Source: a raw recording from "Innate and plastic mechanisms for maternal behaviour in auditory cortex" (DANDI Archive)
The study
Virgin female mice can learn to retrieve isolated pups while co-housed with a mother and litter. The authors imaged calcium in excitatory or inhibitory auditory cortex neurons of female mice during tones, pup distress calls and calls morphed in tempo, asking how much sensitivity to calls is innate and how experience and oxytocin shape it.

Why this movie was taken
It is one of many recordings. NV108 (C57BL/6) is a pup-naive virgin never co-housed with pups, a control for hearing calls under the microscope on three consecutive days. Prototypical calls (most common interval between syllables) were played; the file name lists 71b, j6a and 61f. Sound times are not stored. In vivo two-photon imaging of excitatory neurons, one grey panel; a cell brightens as calcium rises with firing. The indicator is not named. The rate is 3.9 frames per second; the clip runs 0 to 58.11 s, from raw frames 854-1087 of 1220, so it starts mid-recording. A 7-frame running mean (1.8 s) and 1.3 px smoothing blur fast events; flickering grain is photon noise. Contrast is fixed, motion and bleaching are uncorrected, scale is unknown, and the view may be rotated or mirrored. The clip was not chosen for its content and may be uneventful.

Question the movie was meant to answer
Do excitatory neurons in a pup-naive female change brightness while prototypical calls are played, and if so which cells and when?

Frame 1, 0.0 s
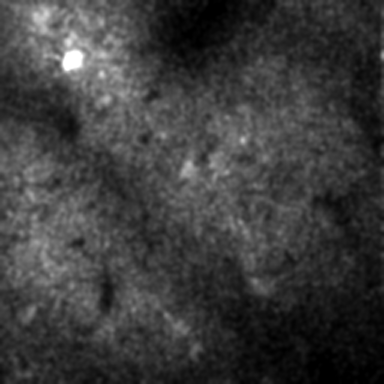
Excitatory neurons of the auditory cortex sit here in a felt of their own dendrites and axons, the neuropil, threaded by blood vessels that carry no indicator and probably account for the dark bands and small dark holes. When such a neuron fires, calcium enters through voltage-gated channels, binds the indicator and brightens the cell, then is pumped out over a second or so. Pup calls reach these neurons through the thalamus, and local inhibition normally keeps responses brief and sparse. In this pup-naive female, the experiment asks which cells calls recruit without maternal experience.

At this moment most of the population looks quiet: the neuropil gives a diffuse, uneven glow, and only a few soma-sized patches, including one near the middle of the tissue, rise modestly above it. One compact cell body is saturated, with a thin process apparently leaving it. It could be firing strongly, but a single frame cannot separate that from heavy indicator expression or a sick, calcium-loaded cell; if it never dims, the latter two become likelier. Because the clip begins mid-recording and sound times are missing, this is not a guaranteed pre-call baseline, and calls may already have been played.

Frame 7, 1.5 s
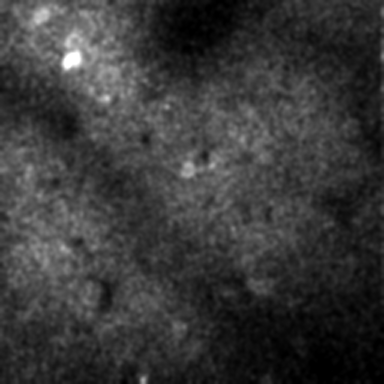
The saturated neuron has begun to extrude its calcium, so the clip opens during the decay of a burst that probably started before 0 s. Its clipped core shrinks by more than a third in 1.5 s, and the thin process beside it fades with the soma, as expected if one cell's calcium is falling throughout. This already argues against a sick cell that is permanently loaded.

A longer process in the lower tissue and a small point near the middle fade too, probably other dendrites or axons returning to rest. At the lower tissue edge a point smaller than a soma brightens from about 0.3 s and is near its peak by 1.5 s, so calcium entry into a process there is plausible.

The dark, unlabelled holes and the resting cell bodies keep their places, and their flicker is no larger than that of plain neuropil, so a change of depth is not needed to explain these events. Just above the saturated neuron, a ring-shaped soma stays visible, its dim centre probably a nucleus that excludes most of the indicator. No group of cells rises together, and nothing can be assigned to a call.

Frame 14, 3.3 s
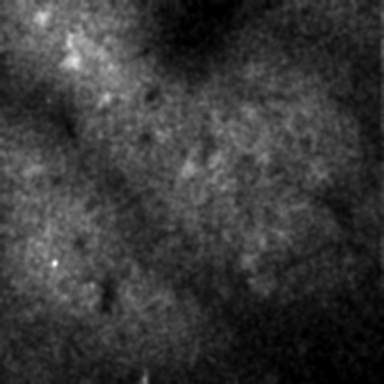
The saturated neuron's burst is over, and the cell is pumping out the calcium it admitted. Its soma falls from clipped to modestly above the neuropil over about two seconds, leaving a dim, irregular cell body at its site. The fall is confined to this cell: the ring-shaped soma just above it, the mid-tissue cell and the dark holes persist, so calcium extrusion explains the dimming better than the focal plane leaving the soma. Constant saturation from overexpression or calcium overload is now unlikely.

The point at the lower tissue edge also fades, to about half by 2.8 s, a transient of a couple of seconds after allowing for the averaging.

In the lower-left neuropil, a bright point far smaller than a soma emerges at about 2.3 s and strengthens steadily. It is probably a dendrite or axon cut in cross-section and filling with calcium; a fixed autofluorescent granule would not switch on like this. No group of somata brightens together, so no call response can be identified.

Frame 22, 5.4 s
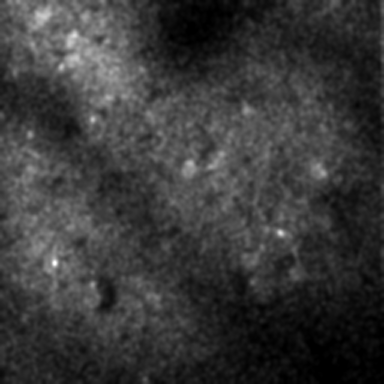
Several small neuronal elements now become active one after another, without a shared onset. The lower-left point peaks at about 4.1 s and stays bright, with faint strands above and below it, so it is probably part of a longer dendrite or axon filling with calcium.

In the lower-right tissue, a soma and the thin curved process leading to it brighten together from about 3.8 s, half-way up by 4.4 s. Soma and process rising as one suggests a single neuron whose spikes load both compartments. A compact spot near the end of that process rises more abruptly at about 5.1 s; its different timing suggests another process beside it.

A rounded soma near the right margin also strengthens, half-way up by about 4.6 s. Around these sites the dark holes flicker only as much as the surrounding neuropil, so firing is a better explanation than a depth shift.

The formerly saturated neuron continues to decline to a faint remnant. These onsets are spread over about two seconds and across the tissue, and without sound times they cannot be tied to a call.

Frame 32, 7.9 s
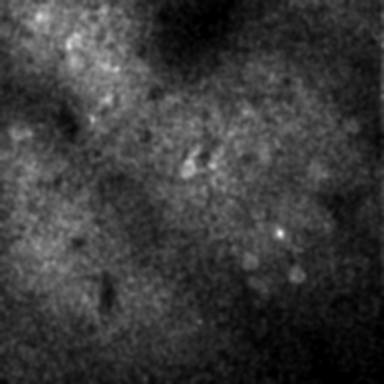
Excitatory neurons and their processes keep producing separate calcium transients, each rising quickly and fading over a second or more. The compact lower-right spot is the brightest: it peaks at about 6.7 s and is declining in place by 7.7 s. At roughly half a soma's width, it is probably a dendrite running along the depth axis or the tip of a cell body. The soma near the right margin peaks at 5.9 s and is half gone by 7.9 s, a decay against steady surroundings that favours firing.

Two points in the upper neuropil flash between about 5.4 and 7.9 s, peaking within a third of a second of each other, so they may belong to one branching cell or share input. The lower-left point falls to half by 6.4 s.

The lower-right soma dims near 7 s with its process, then brightens again without it by 7.9 s, while the two rounded cells beside it are steadily labelled. A soma at the left tissue edge also begins to rise, and the mid-tissue cell gains an upward process. These late onsets come close together, but no call can be assigned without sound times.

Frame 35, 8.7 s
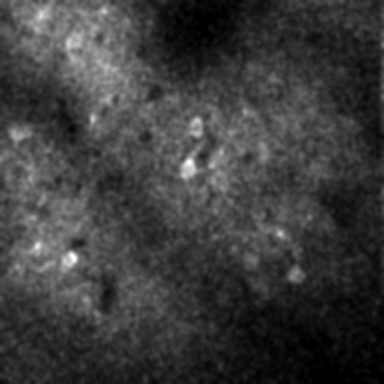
A group of excitatory neurons now fires nearly together, the first coordinated activity in the clip. About a dozen sites scattered across the tissue pass half of their rise between roughly 7.2 and 8.5 s, more than chance clustering of the clip's separate onsets would give. They include a soma at the left tissue edge and the lower-right soma (about 7.7 s), the ring-shaped soma above the mid-tissue cell (7.9 s), the mid-tissue cell with its slender upward process (8.2 s), a point in the lower-left neuropil (8.2 s) and the lower-left soma beside the unlabelled gap (8.4 s). The ring shapes probably reflect indicator kept out of the nucleus.

The neuropil also brightens by about 5%, which fits many unresolved axons and dendrites being active, although a small change in overall brightness could contribute. The dark holes and resting cells keep their places, so a depth shift is not needed.

Shared thalamic input evoked by a call would produce such a volley. So would a spontaneous network event or a change in arousal, and without sound times these cannot be separated. The 1.8 s averaging hides the true order of firing.

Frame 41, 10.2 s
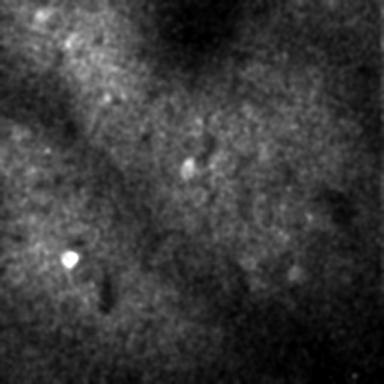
The coordinated volley peaks and most of its members begin to recover, while the lower-left neuron goes on to a much stronger and longer response. The left-edge and lower-right somata peak at about 9.0 s, the ring-shaped soma above the mid-tissue cell at 9.2 s and the mid-tissue cell at 9.5 s. The ring-shaped soma is down to half by 10.2 s, and the lower-left point falls equally fast. These cells dim at their own sites with the holes around them unchanged, as expected when a brief burst ends and calcium is pumped out.

The lower-left soma clips by about 9.2 s, and its dimmer centre disappears in the glare. It remains clipped at 10.2 s as the others fade, so it probably fires more spikes or for longer; clipping hides its true peak.

The differing decays suggest a shared trigger followed by cell-specific firing. In awake rat auditory cortex, sounds typically drive strong firing in fewer than 5% of neurons at any instant (PMC2214813), so a small group with one dominant cell would be unsurprising after a call. It would fit spontaneous activity equally well.

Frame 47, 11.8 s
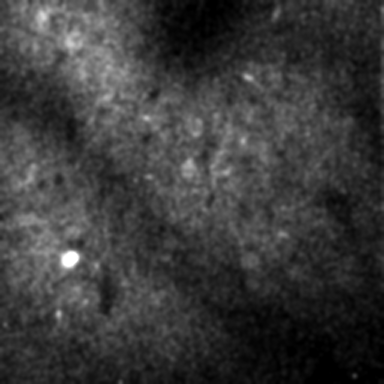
The lower-left excitatory neuron stays strongly active after the rest of the group has recovered. Its soma remains clipped from about 9.2 s to 11.8 s, with little change in size. A single brief burst would normally have begun to decay, so continued or repeated spiking probably keeps its calcium high, although a slow indicator could lengthen the plateau. Clipping hides smaller ups and downs.

The mid-tissue cell falls to half by 10.8 s and is at rest by 11.8 s; the left-edge and lower-right somata follow a similar course. Their parallel decline completes a transient shared by several cells. The ring-shaped soma above the mid-tissue cell makes a second, much smaller rise at about 11.3 s, so it may have fired a few more spikes.

From about 10.8-11.5 s several fine processes brighten, among them a short segment in the upper-right tissue, small points around the mid-tissue cell and a point below the lower-left soma. They are probably active dendrites or axons. Their onsets cluster loosely, but not beyond what chance could produce, and no call response can be identified.

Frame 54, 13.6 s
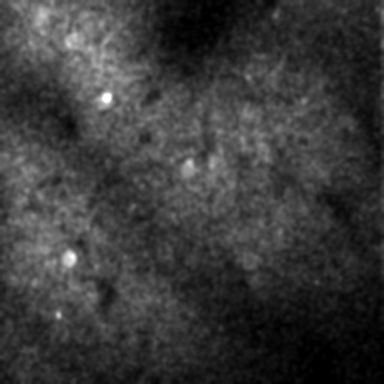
The lower-left neuron finally begins to recover as a second strong neuron takes over. Its soma starts to dim at about 13.1 s and has nearly stopped clipping by 13.6 s, at its own site and beside the same unlabelled gaps. This fits slower spiking with calcium being pumped out, after about four seconds of clipped signal, and rules against a permanently calcium-loaded cell.

As it dims, a compact structure in the upper-left neuropil brightens steeply where a faint resting spot was visible. It begins at about 13.1 s and is already clipped at its core and still rising at 13.6 s, close to the fastest rise the averaging allows. Rapid calcium entry during a burst of spikes is the likeliest cause.

The fine processes that lit up earlier are fading: the upper-right segment is nearly gone, and the point below the lower-left soma peaks at about 12.0 s and drops to half by about 13.8 s. The mid-tissue cell is back at its resting level. Activity has therefore passed from a small group to two strong cells with separate timing, and no call can be linked to it.

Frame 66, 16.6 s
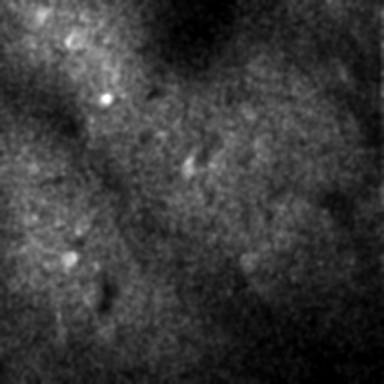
The upper-left structure now completes the sharp phase of a calcium transient, as expected from a burst of spikes. It rose in about 0.7 s, peaks near 14.8 s, keeps a clipped core beyond 16 s and is still bright at 16.6 s, so the fall is slower than the rise. That asymmetry is typical of a calcium indicator and hard to obtain from a passing change of focus. At its peak it is nearly as wide as the lower-left soma, so it is probably a cell body, although clipping glare enlarges both.

The lower-left soma does not decay smoothly. It pauses, brightens again slightly to about 15.5 s and then dims, so it probably fired a few more spikes before stopping.

Below it, a thin process becomes visible from about 15.6 s where a point had been, probably more of the same active dendrite or axon. The ring-shaped soma in the upper-left tissue and the mid-tissue cell change little beyond noise. Two strong cells overlap here without sharing an onset, and without sound times neither can be tied to a call.

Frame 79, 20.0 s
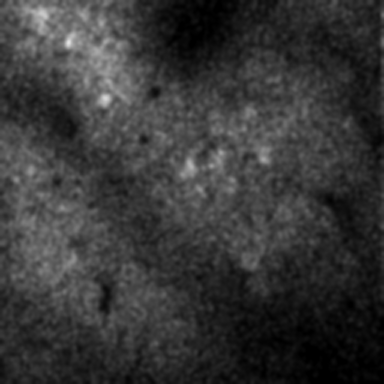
The two strong neurons return towards rest as their calcium is extruded. The lower-left soma passes half of its peak at about 16.9 s and is close to the neuropil by 19.2 s, while the unlabelled gaps beside it remain. A resting soma with little free calcium is barely brighter than neuropil here, as this cell's site was before it first fired, so its near disappearance does not require loss of focus. The upper-left structure falls quickly until about 17.7 s, then holds at modest brightness, above its earlier resting level; a few spikes may be maintaining it.

A faint point below the upper-left structure brightens at about 17-18.5 s and fades, probably a brief event in a process. The mid-tissue cell stays at its resting level, and the dark holes stay where they were.

By 20.0 s a soma-sized patch to the right of the mid-tissue gap and a small point beside the gap are starting to brighten together, so a new pair may be beginning to fire. With most cells quiet, activity is sparse, and no call response can be identified.

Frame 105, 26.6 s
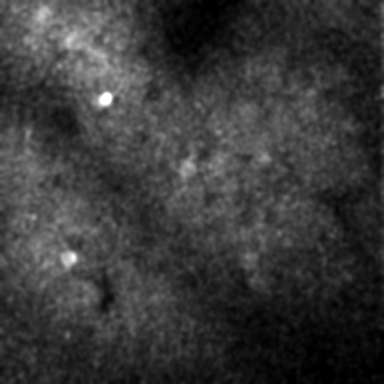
Two separate pairs of neuronal sites fire in turn, each member rising close to its partner. A small point beside the mid-tissue gap and a soma to its right brighten from about 19.5 s, peak at 21.2-21.5 s and fade to half by about 23 s. The mid-tissue cell between them does not change. A rise of about a second and a slower decay in place are what spiking and calcium extrusion should give. The two could share input, or the point could be a process of the same or another cell.

The upper-left structure declines slowly to its resting level by about 25 s. It then rises steeply, passing half-way at about 25.9 s and clipping by 26.6 s. The lower-left soma follows at its former site, half-way by about 26.4 s, with the dimmer centre of a nucleus at first visible.

The gaps beside both cells stay in place, so these are probably real bursts half a second apart, a lag the 1.8 s averaging cannot resolve well. The lower-left cell was evidently quiet rather than absent. Without sound times, neither pair can be linked to a call.

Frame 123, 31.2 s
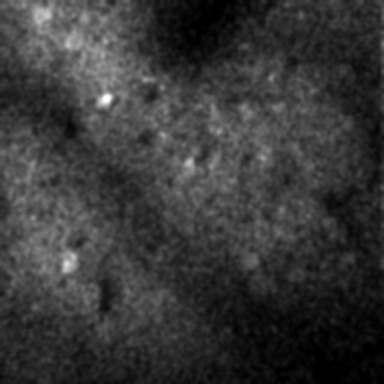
The lower-left and upper-left excitatory neurons complete overlapping bursts, and the lower-left cell gives one of the clearest calcium decays in the clip. Its soma climbs to uniform clipping by about 27.4 s, begins to fall at about 29 s and is at half by 30.5 s. It fades in place, with the same unlabelled gaps beside it. Its rise took about a second and its fall several, as expected from a burst of spikes followed by extrusion; its uneven interior at 30.5-31.2 s is probably the nucleus emerging as the glare subsides.

The upper-left structure rises about half a second earlier and declines a little more slowly, still clipped at a small core at 30.7 s. Shared input could start both, with different spike numbers or calcium handling setting their decays. Chance overlap is also possible.

The neuropil brightens by about 4% around 27.6 s, and a faint patch beside the longer gap rises and falls from about 27 to 29 s. These hint at wider network activity, although few other somata join. The mid-tissue cell stays near rest. A call, spontaneous activity or arousal could each be the trigger, and sound times would be needed to tell.

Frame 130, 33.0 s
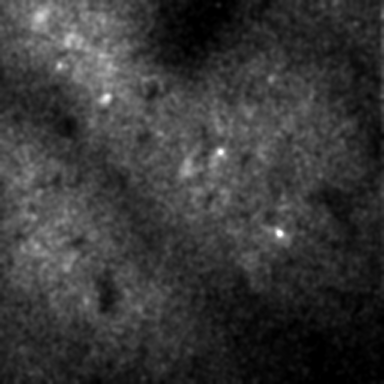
Three small neuronal processes become active within about a third of a second, as the two strong cells fall quiet. One bright point beside the mid-tissue gap passes half of its rise at 32.0 s; another in the lower-right tissue and a weaker one in the upper-left neuropil follow at about 32.3 s. The first two sit exactly where points brightened before, near 21 s and 6 s. Each is far smaller than a soma, so they are probably dendrites or axons cut across their length and filling with calcium, although the top of a cell body is possible.

Their near-synchrony could mean shared input or branches of one cell, but three sites are too few to exclude chance, and the averaging blurs their order. The cells and dark holes around them keep their places.

The lower-left soma reaches the neuropil level at about 32.5 s, completing its calcium decay, and the upper-left structure continues down without clipping. Somata are otherwise quiet. If calls reached this patch now, they recruited no visible group of cell bodies, but sound times are needed to say so.

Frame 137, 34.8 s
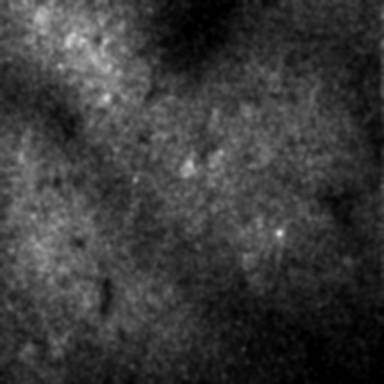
The two bright points recover one after the other, as calcium is cleared from separate processes. The point beside the mid-tissue gap starts down at about 33.8 s and is at half by 34.6 s. The lower-right point peaks at 33.8 s, begins to fall by about 34.6 s and remains visible at 34.8 s. Both fade in place, and the somata and dark holes nearby persist, so falling calcium explains the fading better than the plane leaving two dendrites. Their similar onsets but staggered decays suggest that any shared trigger was followed by different amounts of calcium.

The weaker upper-left point also fades. A short elongated process in the lower-left neuropil, active during the earlier group event, flashes again: it rises from about 32.5 s, peaks at 34.0 s and is half gone by 34.8 s. Faint branching processes appear near the lower tissue edge at about 34-35 s.

The upper-left structure keeps declining, while the mid-tissue cell stays close to its resting brightness. Activity in this interval is carried by processes rather than cell bodies, and no group of somata suggests a call response.

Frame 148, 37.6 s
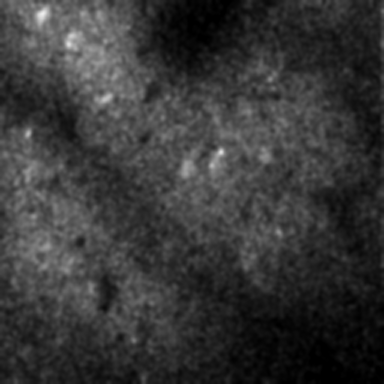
The processes around the mid-tissue gap become active again, now with two faint cell-body events. The point at the upper end of the elongated structure beside the gap rises from about 36.1 s, half-way by 36.4 s, and peaks at 37.6 s. The soma to its right brightens with it, but to less than a fifth of its rise near 21 s. Their repeated pairing makes shared input or a connection more likely, although the unequal sizes show that they are not locked together.

The neuron that was saturated at the start also shows a small, diffuse rise at its old site, from about 35 s to 37.5 s, probably a few spikes. A point at the left tissue edge appears from about 36.4 s, and the branching processes near the lower edge fade by about 37 s. The lower-right point completes its decay to a faint remnant.

The bright soma in the upper-left corner fluctuates only as much as equally bright neuropil, so no firing can be read from it. The mid-tissue cell and the lower-left soma stay quiet. These few weak events, without sound times, do not show a call response.

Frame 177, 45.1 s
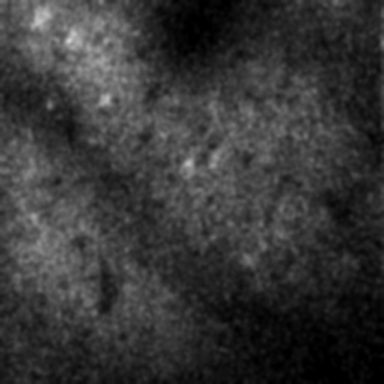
The excitatory population is mostly quiet over these seven seconds, with brief events in processes and one modest, slow rise in the upper-left structure. In the lower-left neuropil an elongated process rises at about 38 s, peaks at 39.4 s and is gone by 41 s. It occupies the site that was active in the group event near 9 s and again near 34 s, so it is probably the same dendrite or axon firing repeatedly. A small spot beside the longer gap and a point at the left margin brighten in the same second, so the three may share input; the lower-left soma itself stays at rest.

The point beside the mid-tissue gap fades by about 38 s, then rises again weakly to 40.4 s. The soma to its right has returned to rest.

The upper-left structure climbs gradually from about 40 s to a peak at 43.0 s and falls to half of that rise by 44.5 s. This is slower and smaller than its bursts, which suggests scattered spikes rather than one volley. A point near the right margin flashes at about 43 s. No group of somata brightens together, so no call response is evident.

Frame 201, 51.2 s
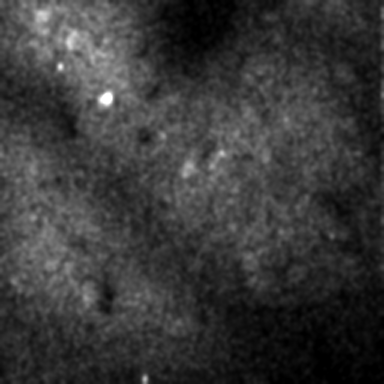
The upper-left structure fires again, preceded by a small set of active processes. After falling to rest by 49-50 s, it jumps to clipping by 51.2 s, passing half-way at about 50.7 s, a rise as steep as the averaging allows. The unlabelled holes around it are steady, so rapid calcium entry during a burst of spikes is the best explanation. This is its third strong brightening. The lower-left soma does not follow, which weakens the idea that the two cells share a consistent input.

Before it, the point beside the mid-tissue gap rises (half-way at 49.4 s) and peaks at 50.7 s, and a point at the lower tissue edge and one near the right margin brighten from about 48.5-49 s. A point near the upper-left structure joins at about 50.2 s. The gap point and this upper-left point also brightened within a fraction of a second of each other near 32 s, so they may belong to one network or cell.

Earlier in the interval the cortex is at its quietest, with the neuropil a few percent below its mean. The mid-tissue cell barely changes. One strong event without sound times cannot be tied to a call.

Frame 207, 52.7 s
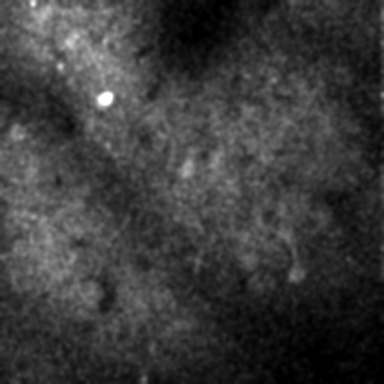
The upper-left structure stays strongly active while a second small group of neurons joins in. It remains clipped from 51.2 to 52.7 s and peaks at about 52.2 s, so spiking probably continues; clipping hides its true peak.

In the lower-right tissue, a soma and the thin curved process reaching it brighten together, half-way up by 51.5 s and peaking at 52.7 s. This is the neuron that lit with the same process near 5 s, and its soma brightened again at 9 s. A ring-shaped soma at the left tissue edge rises in step with it, also half-way at 51.5 s, its dim centre probably a nucleus with little indicator. These two distant cells also rose together at 7.7 s, so they may belong to a small co-active ensemble driven by common input. The cells and holes around them do not change, so returning to an earlier depth is not needed to explain the match.

The points near the upper-left structure and at the lower edge decline, and the mid-tissue cell barely changes. The co-activation is smaller than the volley near 8 s. A call, spontaneous activity or arousal could produce it, and sound times are missing.

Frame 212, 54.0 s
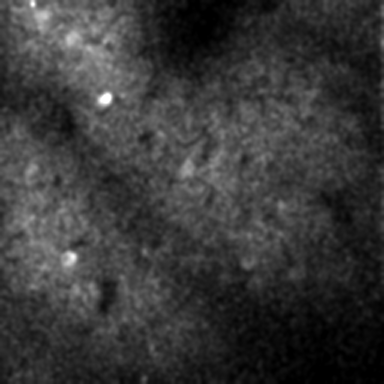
The lower-left excitatory neuron begins to fire again as the paired cells recover. Its site stays near the neuropil level until about 52.7 s, then a soma with a dimmer centre, probably the nucleus, emerges and brightens steadily, half-way up by 53.5 s and nearing clipping on one flank by 54.0 s. The rise is confined to this soma, and the unlabelled gaps beside it are unchanged, so calcium entry during spiking is likelier than refocusing. A quiet cell of this kind is nearly invisible against the neuropil, which is why its outline appears only as it becomes active.

The lower-right soma and the left-edge soma fall to about half of their peaks by 53.8-54.0 s, again nearly in step, and the lower-right process fades with its soma. Their parallel rise and fall strengthens the case for common input.

The upper-left structure stays clipped but its saturated core shrinks by about a third after 53 s, probably the start of calcium decay. The lower-left cell follows it by nearly three seconds, too long a lag to support one shared trigger, and without sound times a common call cannot be shown.

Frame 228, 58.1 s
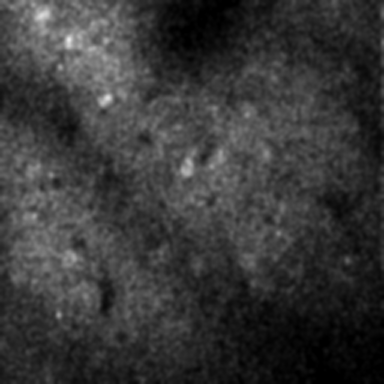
The two most active excitatory neurons stop firing and extrude their calcium, although neither has fully reached rest when the clip ends. The lower-left soma peaks at about 55 s without filling uniformly as it did near 27 s, which suggests fewer spikes. It then falls to half by about 56.6 s, ending as a faint patch. The upper-left structure starts down at about 54.8 s, reaches half at 56.8 s and leaves a modest remnant in place. The gaps beside both cells persist and no wider structural change accompanies the fall, so calcium extrusion is the likeliest cause.

New small processes become active meanwhile: points in the left tissue and near the lower tissue edge brighten from about 55.5-56 s, the lower one at the site that lit near 12 s. They are probably dendrites or axons.

The mid-tissue cell stays near its resting brightness. Over the clip, most somata stay quiet while a few fire repeatedly, with one volley of about a dozen sites near 8 s and a smaller one near 51.5 s. Without sound times, this neither shows nor excludes a response to calls.

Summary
Auditory cortex excitatory neurons receive call information through the thalamus. Spiking admits calcium, which brightens the indicator until pumps extrude it, and firing is normally sparse: in awake rats, sounds typically drive strong firing in fewer than 5% of neurons at once (PMC2214813). Here most somata stayed near the neuropil glow. One upper-left soma was clipped at 0 s and decayed by about 3 s. The lower-left neuron fired strongly at about 8.4-17 s and 26.4-30.5 s, and less strongly at 53.5-56.6 s. A second upper-left structure, probably a soma, fired at about 13.3-17.4, 25.9-31.5 and 50.7-56.8 s. Their rises took about a second or less and their falls longer, in place, as calcium transients do. Near 8 s about a dozen sites rose together, including the lower-left, mid-tissue, left-edge and lower-right cells. Many smaller events came from dendrites or axons. Resting cells and unlabelled gaps kept their places, and their flicker was no larger than noise, so firing rather than movement in depth explains the main events; small, brief movements cannot be excluded.

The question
Yes, for brightness; not answerable, for calls. Some excitatory neurons in this pup-naive female change brightness clearly. The strongest are the lower-left soma and the upper-left structure, three times each. A group including the left-edge, lower-right, mid-tissue, ring-shaped and lower-left somata rises between about 7.2 and 8.5 s, more tightly than shuffled onsets would. The frames at 8.7, 20.0 and 58.1 s show the lower-left cell bright, nearly at rest, then faint again. The left-edge and lower-right somata pair again at 51.5 s, and a soma right of the mid-tissue gap fires with a nearby point at 20-23 s. Without sound times, none of these can be called evoked or spontaneous, and silence cannot be called unresponsiveness.

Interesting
1. The volley near 8 s recruits cells across the tissue, and the left-edge and lower-right somata rise together both then and at 51.5 s. They may form a small ensemble driven by calls, arousal or spontaneous network activity. In another recording of this field from the same day both also brighten at about 3.3 s, although the lower-right cell has other events alone. Confidence is moderate for co-activity, very low for its cause. Aligning full recordings to sound times, pupil size and body video would test this.

2. The lower-left and upper-left cells start half a second apart near 26 s, but about five and three seconds apart in their other events, with the order reversed in the first. A consistent shared input is therefore doubtful, with confidence low from three events each. Correlating their full traces against shuffled timing would test it.

3. Both cells stayed bright for seconds, longer than a brief sensory response would suggest. Prolonged bursting, repeated calls or slow indicator kinetics could explain it; clipping and averaging exaggerate it. Confidence is high that brightness persisted, low that spiking did. Unclipped raw traces, a known indicator and simultaneous cell-attached recording would separate these.

